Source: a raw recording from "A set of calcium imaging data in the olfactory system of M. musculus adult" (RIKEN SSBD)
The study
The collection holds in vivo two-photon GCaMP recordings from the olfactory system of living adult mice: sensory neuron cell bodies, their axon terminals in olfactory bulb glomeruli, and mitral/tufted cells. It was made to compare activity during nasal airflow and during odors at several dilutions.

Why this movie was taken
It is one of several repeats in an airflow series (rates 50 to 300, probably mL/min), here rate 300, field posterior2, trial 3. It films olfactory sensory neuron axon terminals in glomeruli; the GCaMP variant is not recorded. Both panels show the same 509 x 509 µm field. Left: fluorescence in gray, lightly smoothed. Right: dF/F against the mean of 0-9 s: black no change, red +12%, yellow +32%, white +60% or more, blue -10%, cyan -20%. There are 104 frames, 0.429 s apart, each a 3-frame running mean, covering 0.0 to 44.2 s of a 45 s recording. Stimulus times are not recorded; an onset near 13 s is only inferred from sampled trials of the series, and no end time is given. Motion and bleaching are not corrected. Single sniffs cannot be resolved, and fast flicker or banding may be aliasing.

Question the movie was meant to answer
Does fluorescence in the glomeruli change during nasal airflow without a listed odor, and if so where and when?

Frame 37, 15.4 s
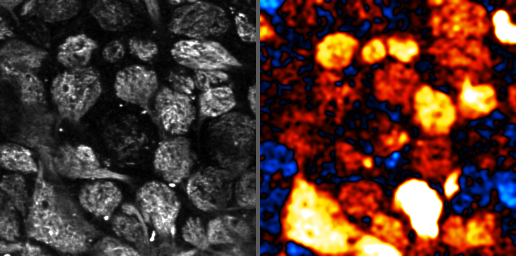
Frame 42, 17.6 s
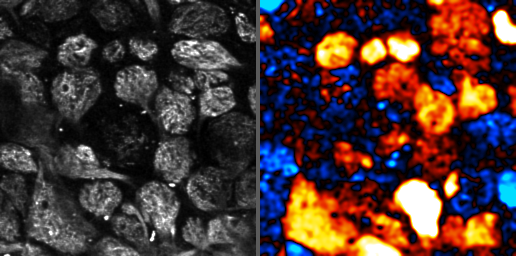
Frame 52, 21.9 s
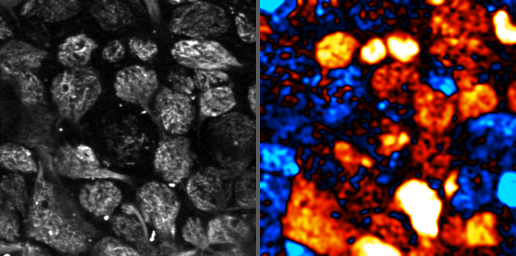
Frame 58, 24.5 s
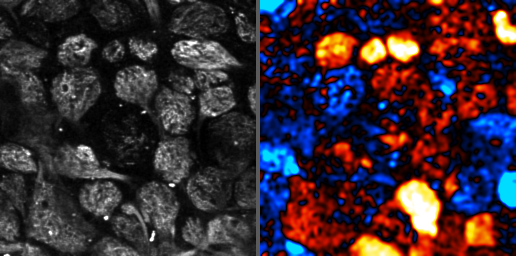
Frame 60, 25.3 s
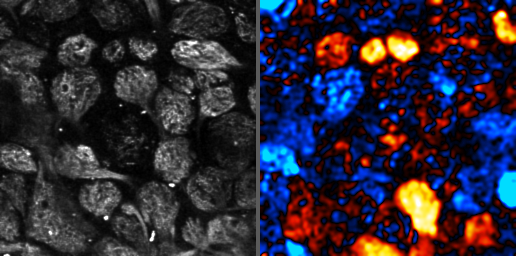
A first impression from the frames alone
Suppressed glomeruli dip after the first excitation, then recover at different speeds. Seen: the first rises appear at 13.3 s, but clear dips appear only near 15.0-15.4 s. They deepen for several seconds, two of them to the -20% floor. The left-edge dip is nearly gone by 27.9 s, while the lower-right-edge one lingers and is about -6% at 44.2 s. The dips largely follow glomerular outlines. Established: GABA-B and D2 receptors on sensory terminals reduce calcium entry. Inference: this could be delayed interglomerular presynaptic inhibition, or loss of tonic firing in receptor types whose background drive falls during airflow. My summary notes that the left-edge and lower-right-edge dips recur in the other trials checked, which favours a link to the stimulus. The background asks only whether fluorescence changes, and does not predict two signs with separate kinetics.

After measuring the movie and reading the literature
Airflow dims some smell-input glomeruli, reproducibly
When air is passed through a mouse's nose without a listed odor, most responding smell-input clusters light up, but in all 6 recordings examined from one field three clusters at its edges grow dimmer, starting within about a second and recovering at different speeds; the cause was not tested.

The cause of these dips was not tested: no receptor block, cell-body imaging, calcium-insensitive label or zero-flow movie is available. What is seen is that airflow does two opposite things to sensory terminals in this one field. Most responding glomeruli brighten, while three edge regions dim in 6 of 6 movies. The lower-right edge falls 34-45%, the upper-left corner 27-49% and the left edge 13-21%, against pre-stimulus differences of at most 6%. Depths are relative because of display black level. The first two are local in all six; at rate 50 the left edge falls no more than its surroundings. Dip maps correlate with this movie at 0.52-0.84, while pre-stimulus maps do not, and 4,385 of 47,348 pixels dip in every movie against none beforehand.

The first reader's timing needs correcting: 15 s is where the colour becomes obvious. On similar scan rows the lower-right dip starts about 0.4 s after the rises and the upper-left dip shows no resolvable fitted lag. Single trials are less tidy, with the fitted lower-right lag exceeding 0.3 s in 4 of 6. By threshold both lag in 6 of 6, but about 0.4 s of that comes from slower kinetics under the 3-frame mean. Recovery differs: the left edge half-recovers before the lower-right edge in 6 of 6, and it overshoots, by 5-12% at 300 and 64% at 50.

Could processing have made this? The running mean blurs onsets but cannot make 20-second dips; the right panel's floor hides their depth, and I avoided it. Drift is at most 0.3 pixel, and texture scales with brightness in two of three regions. Lower-right texture is less stable, and the dim right glomerulus looks diffuse, so a focus contribution is not wholly excluded.

For mechanism, late in-field excitation is about fourfold lower at rate 50, yet the lower-right dip is unchanged. That argues against simple lateral inhibition, but it is one trial, early excitation was similar, and glomeruli outside the field are unseen. Residual lag and late recovery point the other way. I lean to loss of tonic, receptor-specific drive (0.45) over presynaptic inhibition (0.27).

Terminal decreases are a known kind of response: PMC7335155 mentions inhibitory odor responses in glomeruli, and PMC13116878 describes the tonic, airflow-dependent activity they could subtract from. I found no open report of airflow-evoked dips with these kinetics, but the probable source, Iwata 2017, could not be read.

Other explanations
1. Interglomerular presynaptic inhibition (GABA-B/D2), 0.27. FOR: residual lags, outlasting excitation; receptors on terminals (established). AGAINST: late in-field positive signal is 15.8-19.1 at rate 300 and 4.7 at 50, yet the lower-right dip is -44 to -47% vs -44%. This is one trial at 50, early peak excitation is similar at all flows, and glomeruli outside the field are unseen, so not excluded. The larger dipping area at 50 (0.32 vs 0.20-0.24) is not clean evidence: that movie still has 0.22 of pixels dipped at the end. PMC7335155, citing McGann 2005, calls GABA-B reduction largely intraglomerular.
2. Mixture, 0.18: deep dips peripheral; weak late dips lateral or unmasked by fading spillover. The left strip first rises by 6.8% and its ring falls too.
3. Focus or lateral motion, 0.05. AGAINST: drift at most 0.3 pixel, not reversing at offset; opposite-signed neighbours; in upper-left corner and left edge texture keeps r 0.89-0.97 and scales with brightness. FOR: lower-right texture r falls to 0.75-0.89, and fine texture in the dim right glomerulus does not dim at rate 300, so that dip is probably diffuse.
4. Blood-flow absorption or bleaching, 0.05: bleaching fails because dips reverse; absorption could contribute to diffuse dips and to the 50_3 left edge, where the ring falls equally.

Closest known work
Nearest opened: PMC7335155, OMP-GCaMP3 glomeruli in freely breathing mice. Same: says inhibitory responses exist in OSNs and are more easily detected in glomeruli than in cell bodies. Differs: odors, not airflow; no flow series or recovery kinetics in the passages read. Left as possibly new: repeatable airflow-evoked dips with different recovery, and one low-flow overshoot, in one field.
PMC13116878 (opened): tonic, airflow-dependent, glomerulus-specific basal activity in awake mice; nostril plugging lowers it; notes that tonic activity permits graded decreases. Differs: slow Twitch-2B maps of mixed cell types, no airflow-on dips.
PMC7378796 (opened): OSN terminals lock to sniffs; no sustained suppression in passages read.
PMC9352350 (opened): keyword passages gave no terminal suppression.
Not opened: Inagaki et al. 2020 (Cell Reports), known by title from reference lists; Xu et al. 2020 (PMC7443284, not in the open collection); Iwata 2017. These are leads, not tests.

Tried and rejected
Right-panel depth measurement (clips at -20%). First calibration script failed. Absolute onset comparison without scan-row correction, replaced by similar-row comparison; top-first scanning is assumed. Exponential fits for heart-shaped and left-strip regions, and offset fits for several excited regions in 50_3, were unstable or hit bounds. Dark-background ROI too noisy. Bleaching and lateral drift as causes. The heart-shaped and lower-right round regions are too shallow (-1 to -11%) to count as dips. Growth of dipping area at low flow as evidence against lateral inhibition: withdrawn because 50_3 ends with a field-wide decline, and 300_4 already had 0.135 of pixels below -8% before the stimulus.

